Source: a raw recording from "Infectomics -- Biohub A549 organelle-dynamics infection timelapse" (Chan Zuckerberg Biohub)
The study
Live A549 human lung adenocarcinoma cells carrying a fluorescent organelle reporter and a viral-infection biosensor are imaged in 3D over time on Mantis, a label-free and light-sheet microscope, uninfected or infected with Zika or Dengue virus. With this marker, the listed conditions are uninfected (12 fields, wells B1 and B4) and Dengue, MOI 5 (12 fields, wells B2 and C4).

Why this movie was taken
It is one uninfected control field, well B4, with no virus or vehicle added. Top panel: green is TOMM20 (mitochondria), magenta is the mCherry infection sensor. From general knowledge, not the record, such sensors are anchored in the endoplasmic reticulum and enter the nucleus once viral protease cuts them. Bottom panel: label-free phase of the same field, one plane. There are 33 frames, 28.3 min apart, from 3.5 to 18.58 h after the plate's other wells were infected (taking the archive's time as the first frame); 0.178 µm per pixel. Fluorescence is a projection that may not span the whole cell depth, with gamma 0.7 and fixed contrast; the brightest parts can saturate. Bleaching, drift and focus are uncorrected. Fields of one well may overlap. The field was not chosen for any event.

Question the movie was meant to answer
Without virus, how do the mitochondria, the sensor's distribution and the cells' shape and number behave over these hours, as a baseline for infected wells?

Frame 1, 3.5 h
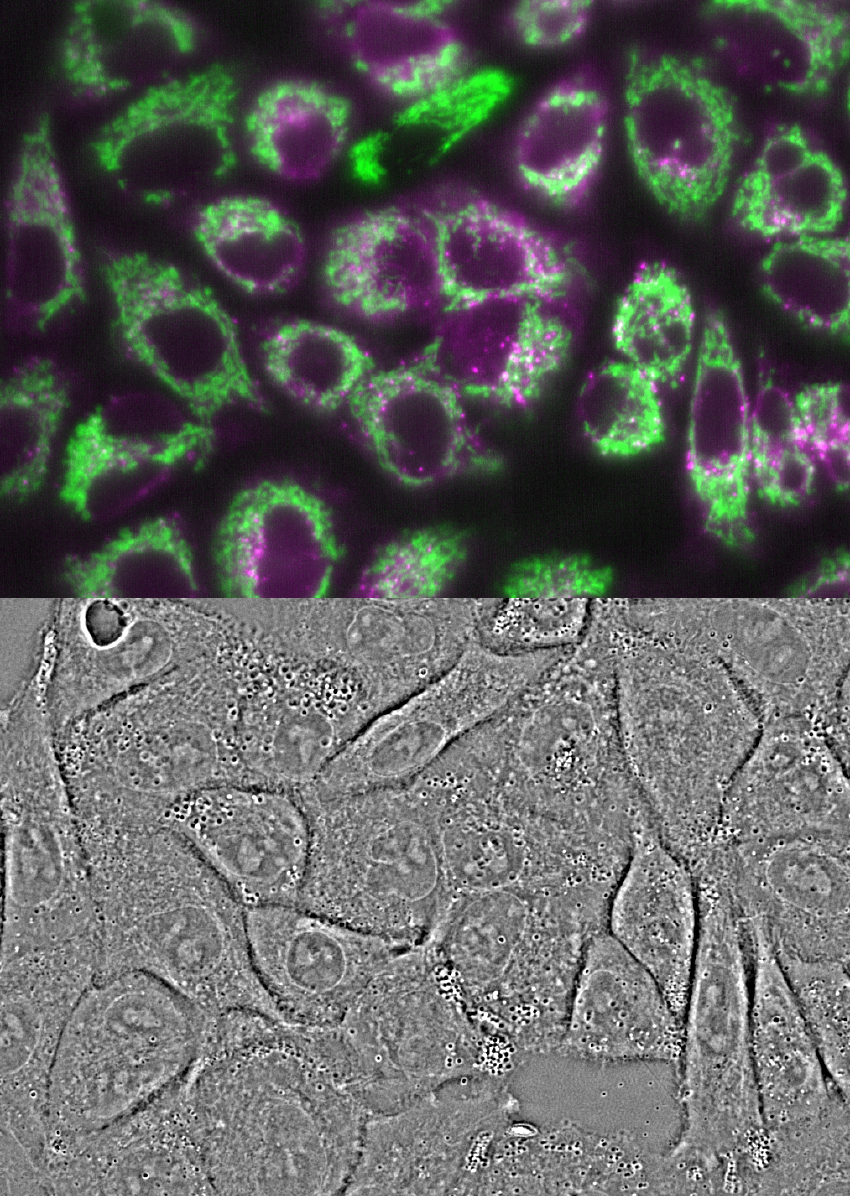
These are A549 cells, an epithelial line from a lung adenocarcinoma, growing as a nearly confluent sheet. Their mitochondria, reported by the outer-membrane import receptor TOMM20, make ATP and are continually reshaped by fusion, fission and transport along microtubules. The mCherry sensor is presumably tethered to the ER until a flaviviral protease frees it to enter the nucleus. No virus is present here, so the field tests how much these features change through ordinary growth, migration and division.

The sheet looks healthy and in interphase: phase shows flat cells meeting at tight borders, nuclei with clear nucleoli, and a cell-free gap of about 240 µm² into which neighbours could spread. A lower-left cell has two nuclei with mitochondria packed between them, and an upper-right cell has one large and one small nucleus, or one deeply lobed one. Mitochondria otherwise crowd around the nuclei, leaving the thin cell margins sparse. One spindle-shaped cell has very strong TOMM20 and almost no sensor, so expression evidently differs between cells.

The sensor lies in a faint haze and in bright perinuclear puncta, probably lysosomes holding acid-resistant mCherry, though aggregates are possible. Many nuclei show weak signal, but each one sampled is dimmer than its own cytoplasm, at about a third to two thirds of it. ER above or below the nucleus caught in the projection would explain that, and a little leaky release is not excluded. Refractile granules clustered in some cells are probably lipid droplets or lamellar-type vesicles.

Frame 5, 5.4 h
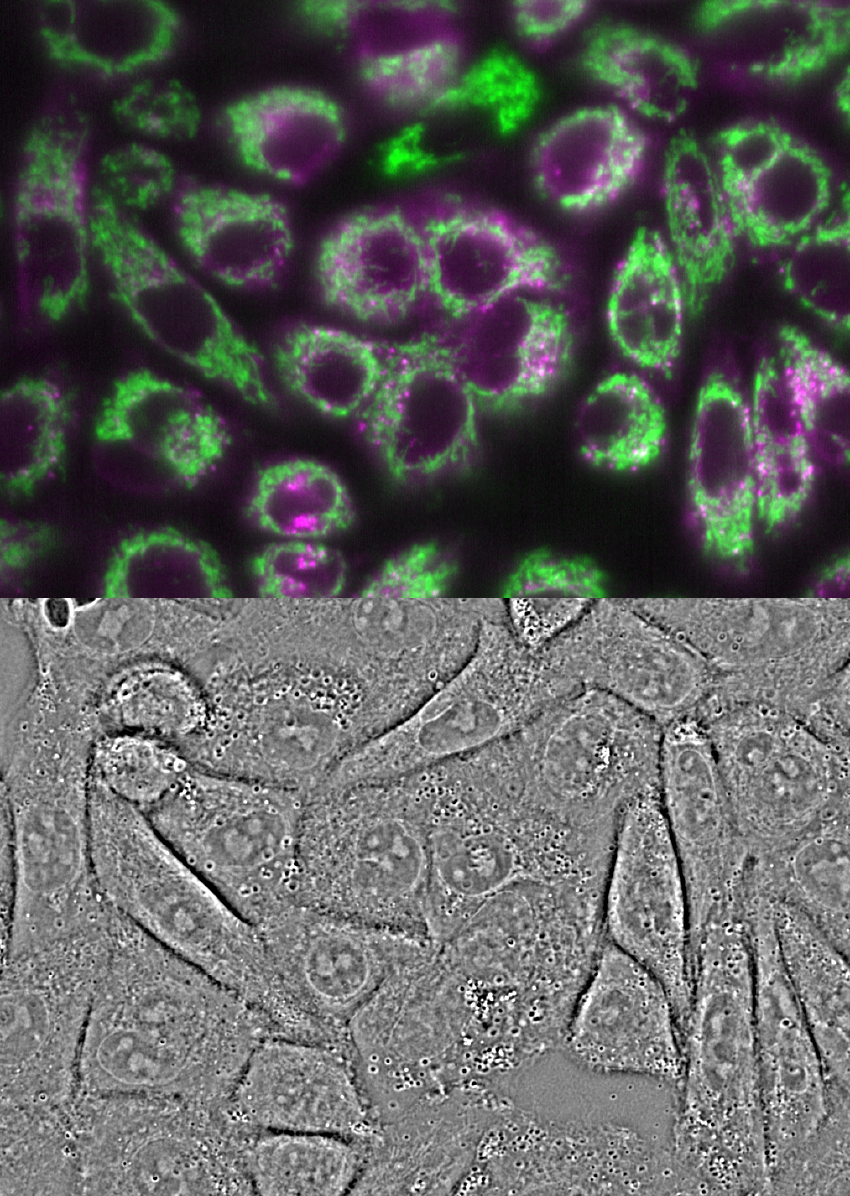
Three cells divide in this interval, so the uninfected sheet is actively cycling. One flat cell on the upper right rounds up by 4.0 h, is two daughters by 4.4 h, and those daughters spread and move apart by 5.4 h. Two others, upper left and lower left of centre, are round at 4.9 h and split by 5.4 h. Each goes from rounding to separation in under about an hour, as expected for mitosis driven by cortical tension and adhesion loss.

The TOMM20 network turns granular and disperses through the rounded cells, consistent with mitotic fission (in other cells, Cdk1 activates Drp1), and threads return in the earliest daughters. In the lower pair, sensor puncta cluster near the shared border and at the opposite side, probably lysosomes regrouping after cytokinesis. Brief mitotic sensor redistribution could therefore be mistaken for infection.

Non-dividing cells keep perinuclear mitochondria, and the cell-free gap barely changes.

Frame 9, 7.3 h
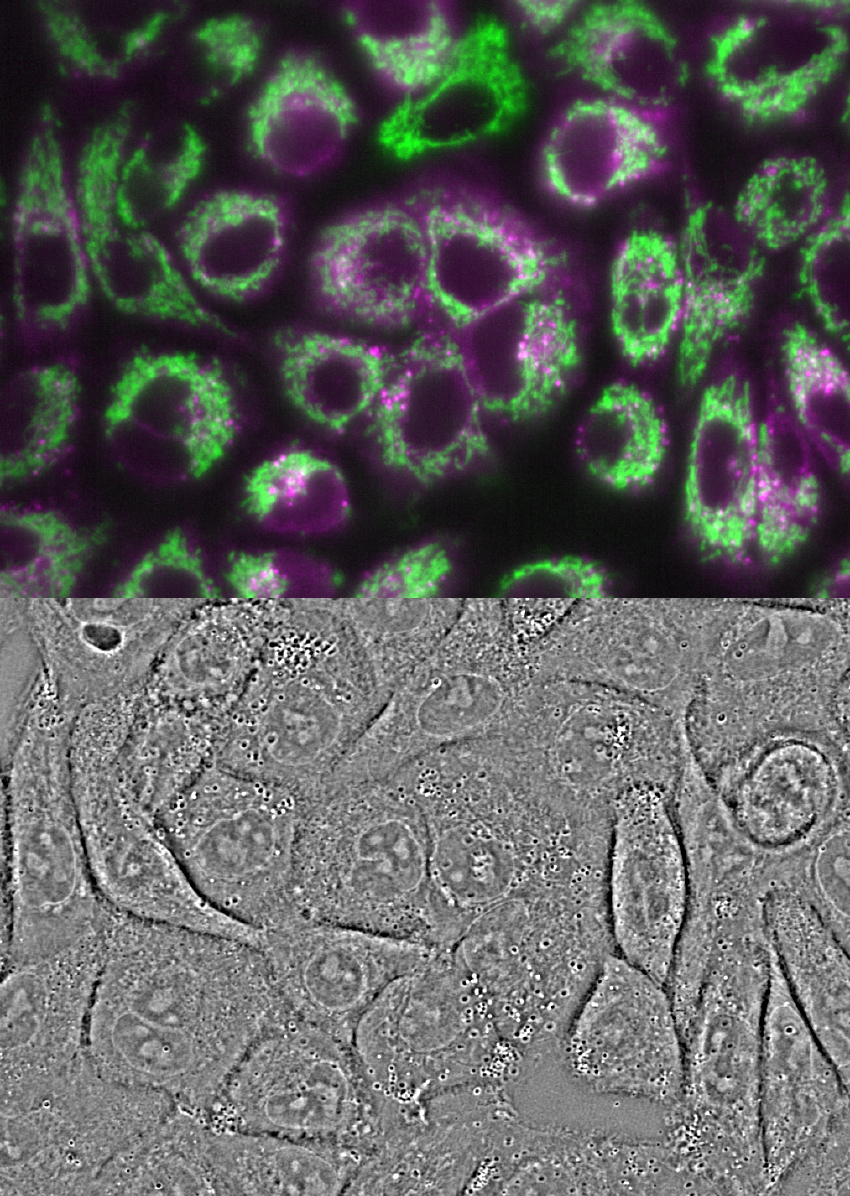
The sheet keeps cycling: two of the earlier divisions finish returning to interphase while another cell enters mitosis. The upper-left daughters flatten and regain visible nuclei, and the spindle-shaped cell beside them now curves around the lower daughter, its mitochondria extending alongside. In the lower-left pair, sensor puncta that lay in separate patches have gathered into one cluster beside each nucleus, probably lysosomes carried by dynein to the re-established centrosome and Golgi region. TOMM20 crowds to the same side.

These two nuclei show clear diffuse sensor signal, but it is not new: their mother's nucleus already held about half its cytoplasmic level before dividing. The upper daughter's nucleus now reaches about three quarters and remains dimmer than its cytoplasm. ER or cytoplasm above and below the nucleus of a smaller, thicker daughter is the simplest explanation; soluble mCherry taken up as the nucleus reformed is possible.

At the upper right, the cell with two unequal nuclei, or one deeply lobed nucleus, begins to retract at 6.8 h and is fully round by 7.3 h, so an abnormal nucleus does not keep it from entering mitosis. Its perinuclear sensor cluster disperses and its mitochondria turn granular, supporting the earlier mitotic reading; separation is not yet visible. The cell-free gap persists, about a fifth smaller.

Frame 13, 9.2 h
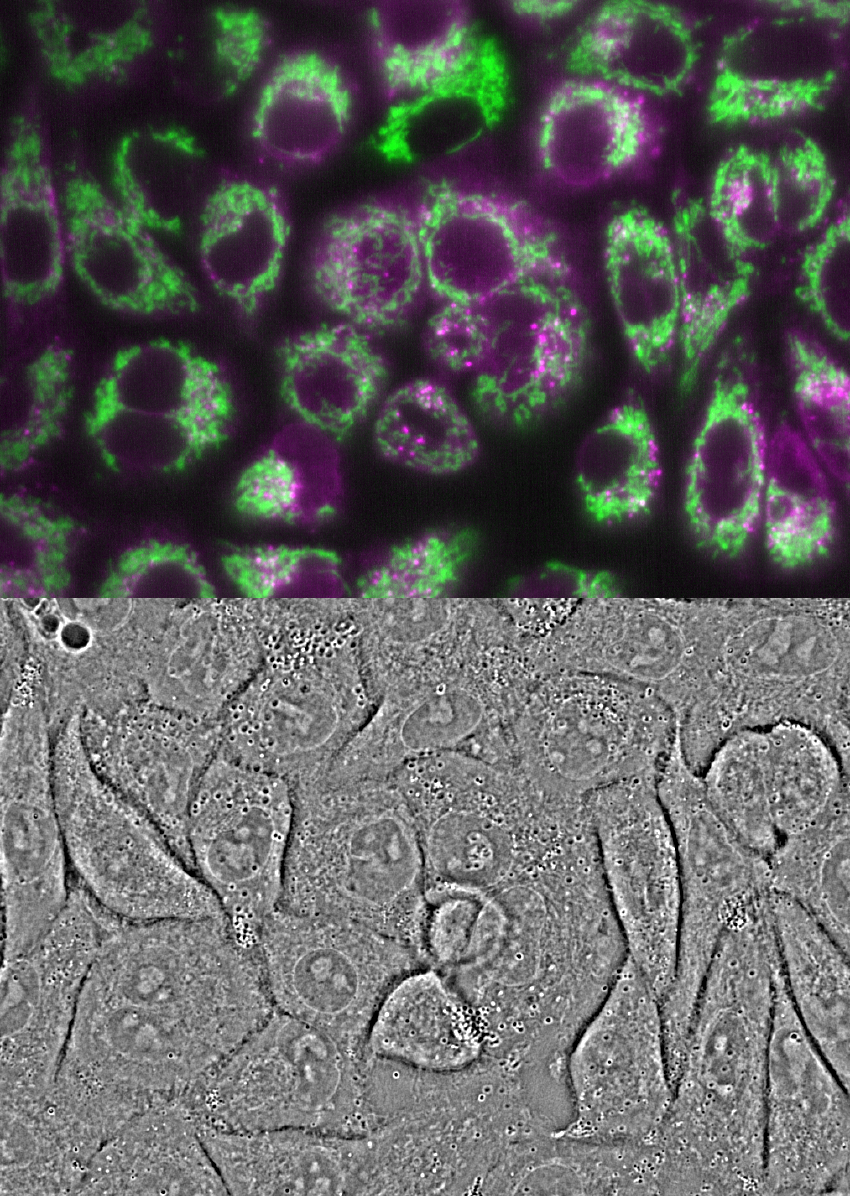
The sheet adds two more divisions. At the upper right, the rounded cell splits by 7.7 h, confirming mitosis, and its daughters re-adhere and spread while TOMM20 recovers short threads. In one daughter the sensor puncta regroup beside the nucleus by 8.7 h. Both daughters' nuclei stay dim, whereas the upper lower-left nucleus still holds about two thirds of its cytoplasmic level four hours after its division. That cell's mother was already hazy over the nucleus, so the difference belongs to the cell, through expression or thickness, rather than to division itself.

A central cell bordering the gap is flat at 8.2 h, round at 8.7 h and two daughters by 9.2 h. Its mitochondria become granular, and puncta are scattered through both daughters. The upper daughter overlaps its neighbour and looks smaller, which may reflect height rather than unequal division.

The gap is now closing quickly, from roughly 190 µm² at 7.3 h to about 130 at 8.2 h and 60 at 9.2 h, probably through neighbours' lamellae; rounding of the central cell only briefly exposes more substrate. In the lower-left binucleate cell, the two nuclei lie side by side and the mitochondrial crescent has closed into one ring around both.

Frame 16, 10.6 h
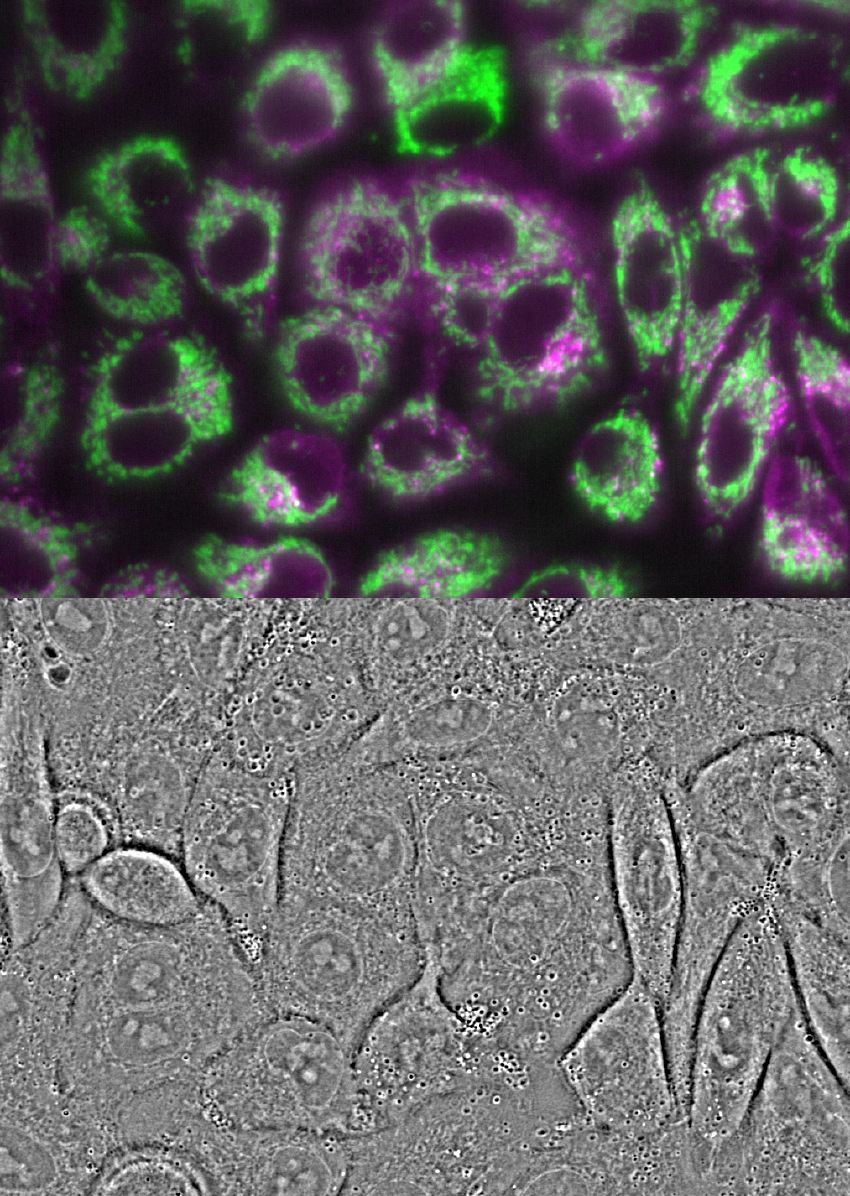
The uninfected sheet divides again while the previous pair settles back into interphase. A tapered cell on the left shortens into an oval by 9.6 h and is two round daughters by 10.1 h. By 10.6 h one daughter is already elongating and re-adhering while its sister stays small and round, so recovery differs between sisters. A cell at the bottom edge retracts and rounds, with grainy TOMM20 and dispersed puncta, and is probably entering mitosis.

The central daughters both flatten within about an hour. The lower one regains TOMM20 threads and extends a process toward its sister, possibly a remaining intercellular link or a retraction tail. The sister now lies low between its neighbours. Only a small remnant of the cell-free gap is left, about 60 µm².

The large cell beside them does not divide, yet its scattered sensor puncta gather into one juxtanuclear cluster. Clustering is therefore not only a post-mitotic event; dynein-driven lysosome transport remains a likely cause. The lower-left nucleus, still hazy with sensor at 10.1 h, loses about half of that signal by 10.6 h. A cleared nucleus in so short a time fits overlying ER or cytoplasm moving aside better than sensor held inside the nucleus, though a focus change may contribute.

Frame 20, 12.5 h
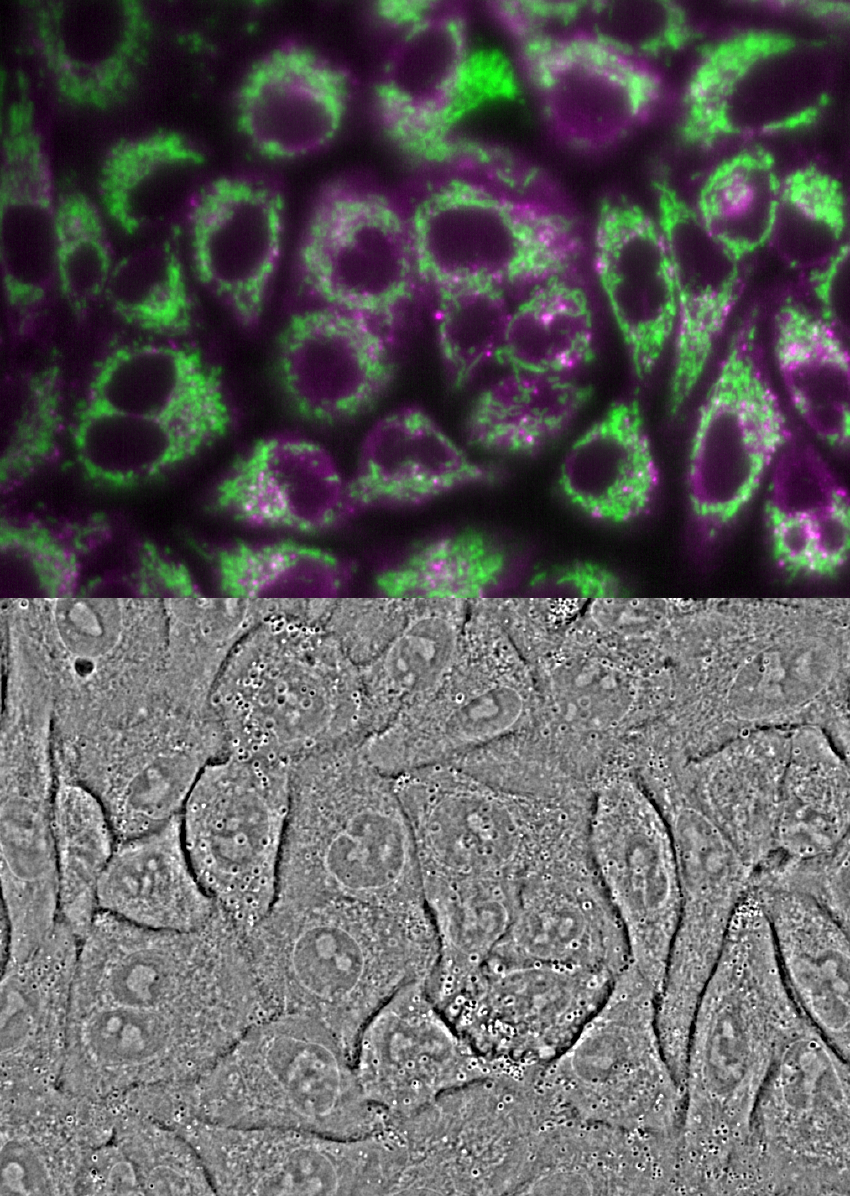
The large central cell divides, so mitosis now adds a cell right beside what remains of the gap. It is round by 11.0 h, pinched into two by 11.5 h and two flattening daughters by 12.0 h. Phase shows blebs at both ends during cleavage, where cortical contraction probably drives cytoplasm outward to relieve pressure. Mitochondria fragment into grains in both halves, and TOMM20 threads return around the reforming nuclei within about half an hour, as fusion presumably resumes. Rounding bares a strip of substrate again at 11.0 h; the lower daughter then spreads over it and over the last remnant, and no cell-free space can be found there by 12.5 h. Migration had closed most of the gap before this division finished it.

This cell's juxtanuclear sensor cluster formed just before mitosis, so it may reflect centrosome-directed transport on mitotic entry. The cluster breaks up during cleavage, then puncta regroup on opposite sides of the upper daughter's reforming nucleus, as they did in the lower-left pair at 5.4 h. Both daughters' nuclei stay dim, and the lower-left nucleus is now clearly darker than its cytoplasm.

On the left, the lagging sister has spread and elongated, so its delay was temporary. The rounded bottom-edge cell appears as two domes by 11.0 h, each with its own ring of mitochondria, supporting division.

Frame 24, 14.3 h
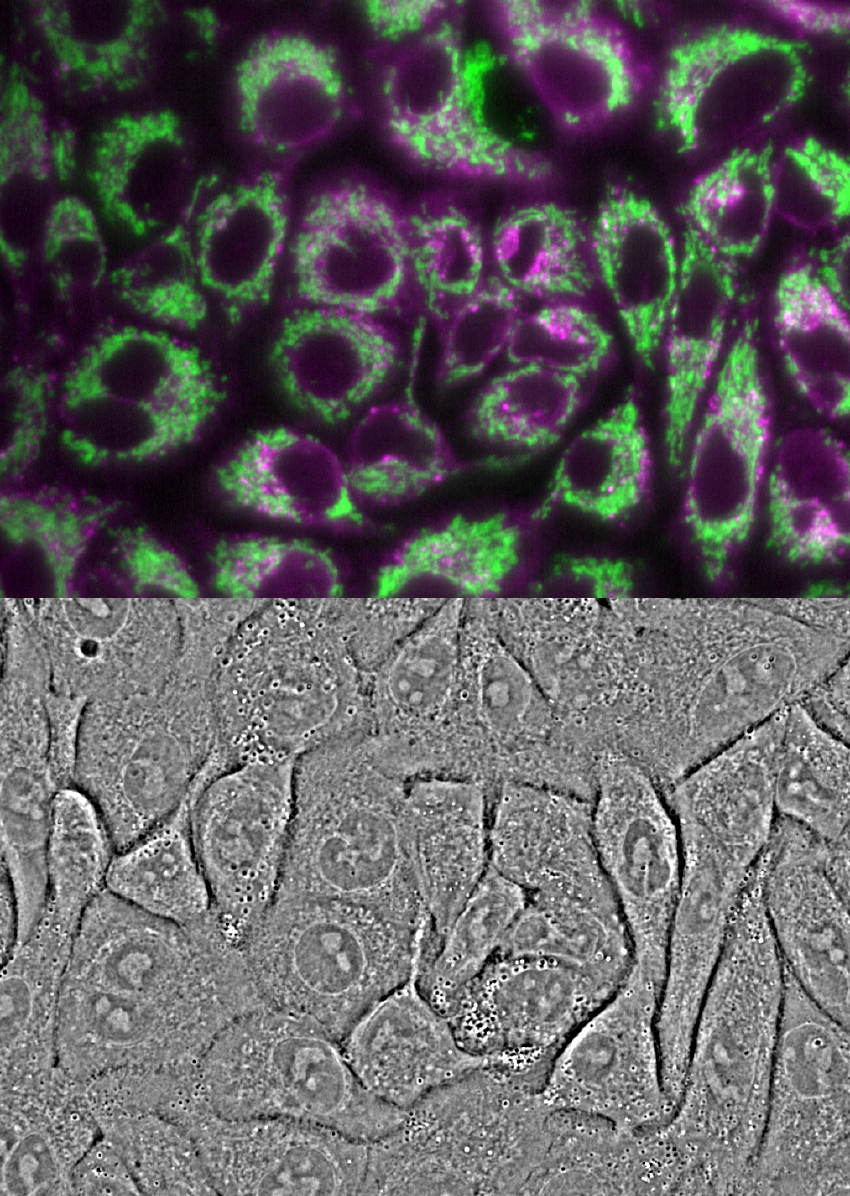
The central group adds another mitosis: the large cell above the recent daughters stays flat through 13.4 h, rounds by 13.9 h and is two separate, already flattening cells by 14.3 h. Its mitochondria spread as grains and short threads around an irregular dark centre, probably where chromosomes exclude them. Both daughters soon have TOMM20 threads around small nuclei. In each, sensor puncta gather in two groups on opposite sides of the narrow nucleus, one toward the sister and one away from her, strongest in the right daughter. The nuclei between them are dark, so the sensor has not entered. The pattern repeats that of earlier divisions and is probably lysosomes regrouping toward the spindle pole and the former midzone.

In the pair from the 12 h division, the upper daughter's puncta condense into a compact juxtanuclear cluster, supporting lysosome regrouping in early G1. The lower daughter rebuilds a mitochondrial ring; its nucleus shows faint haze but is still dimmer than its cytoplasm and has not brightened since 12 h.

A cell bordering the former gap draws into an angular shape with long thin processes, and TOMM20 threads run into the upper one. The binucleate cell remains undivided.

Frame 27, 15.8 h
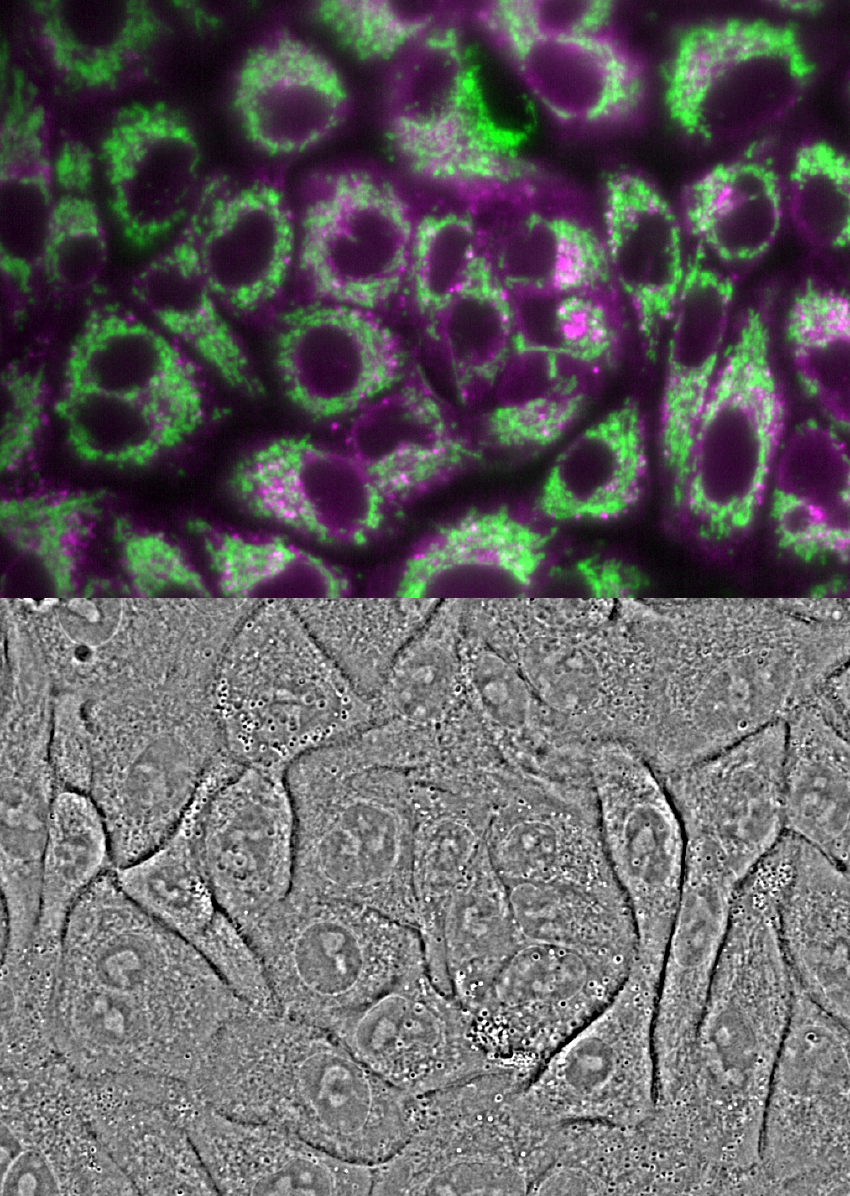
The sheet starts no visible new mitosis in this interval; the central daughters instead settle into interphase. The pair born near 14 h flattens, and the strong phase borders around the group fade by 15.3 h as the cells spread against one another.

Sensor redistribution follows this recovery. In the left daughter the two groups of puncta flanking the nucleus scatter, while in the right daughter they give way to one cluster beside the nucleus, surrounded by mitochondria. Both nuclei round up and stay dark throughout, so the sensor stays in the cytoplasm as the nuclei enlarge. Centrosome-directed transport probably gathers the puncta. Just below, thin branched TOMM20 threads border two nuclei, consistent with a fused, elongated network.

The angular cell bordering the former gap loses its long upper process and flattens against its neighbours; the gap had already closed, so this is rearrangement within a continuous sheet. On the left, a triangular cell extends a wedge along the binucleate cell, with mitochondria entering it, possibly by microtubule transport. The binucleate cell remains undivided.

